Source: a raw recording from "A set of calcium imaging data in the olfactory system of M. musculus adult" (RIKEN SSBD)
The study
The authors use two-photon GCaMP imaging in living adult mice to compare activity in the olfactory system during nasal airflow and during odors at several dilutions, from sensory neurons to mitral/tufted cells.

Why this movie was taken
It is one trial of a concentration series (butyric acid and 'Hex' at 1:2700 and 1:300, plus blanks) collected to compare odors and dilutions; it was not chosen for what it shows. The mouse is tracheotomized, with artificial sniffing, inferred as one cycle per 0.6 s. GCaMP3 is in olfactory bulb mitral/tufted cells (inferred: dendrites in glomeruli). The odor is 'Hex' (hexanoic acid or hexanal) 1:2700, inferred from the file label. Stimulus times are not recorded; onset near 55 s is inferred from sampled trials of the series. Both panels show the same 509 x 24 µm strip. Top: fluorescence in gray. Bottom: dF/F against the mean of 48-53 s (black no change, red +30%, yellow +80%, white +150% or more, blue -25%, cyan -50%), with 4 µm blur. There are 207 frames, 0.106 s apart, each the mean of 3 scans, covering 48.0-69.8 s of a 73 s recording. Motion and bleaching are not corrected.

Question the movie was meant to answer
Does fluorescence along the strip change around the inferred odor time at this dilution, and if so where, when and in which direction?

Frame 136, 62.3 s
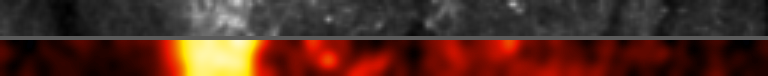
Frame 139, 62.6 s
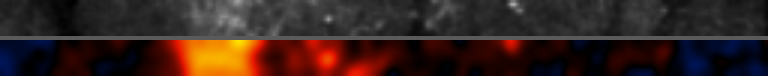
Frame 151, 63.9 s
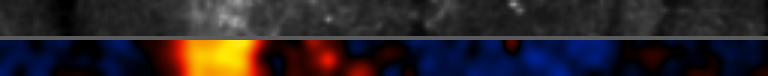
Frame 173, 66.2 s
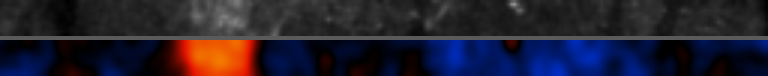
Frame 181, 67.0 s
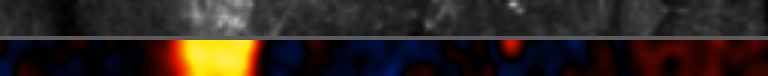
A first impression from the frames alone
One probable glomerulus keeps firing sniff-locked volleys for at least 8 s after its equally strong neighbours fall silent. Seen: from 62.3 s calcium in this domain still pulses every 0.6 s, at about 111-124% above baseline until 64.1 s and about 70% near 69.4 s, while the neuropil toward the central gap and the tufts toward the vessel-like gap are near or below baseline. The neighbours had matched or exceeded it during the odor, so response size does not predict duration. The notes report the same persistence at 1:300 and less than 20% in the blank. Inference: a high-affinity receptor sensing residual odor fits the sniff locking. Slow receptor deactivation that leaves the sensory neurons airflow-sensitive, or bulb activity gated by sniff input, could look similar.

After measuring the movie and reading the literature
One probable glomerulus stays active after odor ends
In one adult mouse, one roughly 47 µm patch of the olfactory bulb, probably a single glomerulus, kept pulsing with the artificial sniffs for at least seven to eight seconds after the 'Hex' response of its strongly active neighbours had ended, in both of the two 'Hex' trials, but the cause is untested because odor at the nose was not recorded.

The tests that would settle the cause cannot be run here: no odor trace, valve times, sensory-axon imaging or sniff halt exists. What follows is one patch in one mouse, in two of two 'Hex' trials.

Three neighbouring regions of mitral/tufted dendrites respond strongly to 'Hex' from about 55 s. When the response ends near 61 s, A, C1 and C2 fall to half by about 61.5 s and to a tenth by 62.3-63.0 s. Patch B, 46-48 µm wide and so probably one glomerulus, does not reach half until 68.7 s and never reaches a tenth. Its cycle mean exceeds every pre-odor cycle in 12 of 12 tail cycles in each Hex trial, across its whole area. The tail is a train of volleys at the 0.6 s sniff period, about four times the pre-odor amplitude. Drift, clipping and repeated frames do not explain it, and averaging three scans could blur it but not create it.

The tail is absent in one blank and one butyric acid 1:2700 trial. After butyric acid 1:300 B's tail is weak while C outlasts the odor. Persistence seems to belong to the odor-glomerulus pair.

The first reader's favoured cause, a sensitive receptor sensing leftover odor, remains plausible but is only partly supported. Early in the tail the signal is not larger after the nominally ninefold stronger stimulus, contrary to the simplest residue model, though there is one trial per dose and the delivered dose is unknown. Volleys also come later in the tail than during odor, by 58-120 ms depending on trial and reference, in 11 or 12 of 12 cycles, with mean brightness nearly matched at the change in Hex 1:2700. Weaker residual odor with longer latency could do this, as could slowly deactivating sensory neurons modulated by airflow. Counting against the second, the phase returns to its pre-odor value in only one of the two trials, and B's airflow phase varies between trials.

No source paper comes with the record; the likely one, by topic, is Iwata, Kiyonari and Imai 2017, which I could not open. The nearest paper I opened, PMC13066794, reports odor-specific OFF activity anticorrelated with the ON pattern. Left as new is continued excitation of an ON patch, sniff by sniff, with later volleys. A 2013 odor-afterimage paper, unread, may already cover it. I judge this a real, repeated instance of a known kind, of moderate interest.

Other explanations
(a) Slow receptor or sensory-neuron deactivation with airflow modulation (about 35%, included above). For: no dose increase; later volley phase. Against: never imaged here; Hex 1:2700 tail does not return to the pre-odor phase (36-58 ms short), and B's airflow phase varies between trials (lead over L 17 ms blank, 71 both Bua, 84 and 118 Hex).
(b) Local bulb persistence or release from inhibition gated by sniffing (about 15%). For: B recovers slightly after the neighbours fall (cycle means 1.53 at 62.2 s, 1.74 at 62.8 s; 1.29 to 1.52 in Hex 1:300). Against: the dip coincides with the phase shift, which can produce it.
(c) Odor delivered to the end of record (about 7%). Against: A, C1, C2 and D fall at 61-62 s in both Hex trials, and B's phase changes. Not excluded without a valve trace.
(d) Motion, bleaching, indicator decay, display, neighbour scatter (under 3%). Against: stable landmarks, flat blank, fast decay in neighbours; subtracting 15 or 30% of A and C1 from B's core keeps the phase shift.
(e) Persistence fixed to this glomerulus: not supported. After Bua 1:300, C outlasts the odor (C2 0.36 at 62.3-64.2 s, 0.12 at the end) while B's tail is weak.

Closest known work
Nearest that I opened: PMC13066794 (passages). Mitral/tufted dendrite glomerular imaging in awake mice, 5 s odors; odor-specific OFF activity persists, but OFF and ON patterns are anticorrelated and sensory activity is said largely to cease after offset. Same: post-odor activity at glomerular resolution. Left as new: an ON-excited patch that stays excited, sniff by sniff under artificial sniffing, with later volleys, in two trials of one mouse.
Patterson, Lagier and Carleton 2013 PNAS (odor afterimage in the bulb): not opened; the id tried was not in the collection, a title search did not find it. Known only by title and citation. It may already contain such cases, so novelty is provisional.
PMC6768483 (passages): a few lateral-bulb glomeruli respond after delivery of 0.1% heptanone but not 1%. Different: post-odor onset, not continuation.
PMC4219419 (passages): slow rise and decay in mitral cells and glomerular interneurons during 15 s odors. Different: single cells; no comparable tail in passages read.
PMC3610170 (passages): mitral/tufted fluorescence follows sniffs; sniff bursts can imitate offset responses. Different: sniffing here is inferred to be machine-paced.
PMC9352350 (passages): odorant sensitivity of glomeruli; passages read do not treat tails.

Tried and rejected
Motion, bleaching, saturation and duplicate frames as causes. A single bright neurite. Neighbour scatter as the cause of the phase shift. Raw processing: each frame averages 3 scans (0.106 s, about 5.7 per sniff), which blurs volleys but cannot create a local tail; the blur widens edges slightly; dF/F against 48-53 s cannot create it, since the gray panel shows it too; a single plane cannot show the whole glomerulus; the excerpt stops at 69.8 s of 73 s, so the end of the tail is unseen. Pre-odor rise in B as a leak sensed by a sensitive receptor: 0.115 against a baseline maximum of 0.027 in Hex 1:2700, not repeated in Hex 1:300 (0.063 against 0.081). Carry-over between trials from resting B/A (1.47 blank, 1.33 Bua, 1.61 Hex): confounded by per-movie contrast, not used. Tail phase equal to pre-odor phase: failed in 1 of 2 trials.

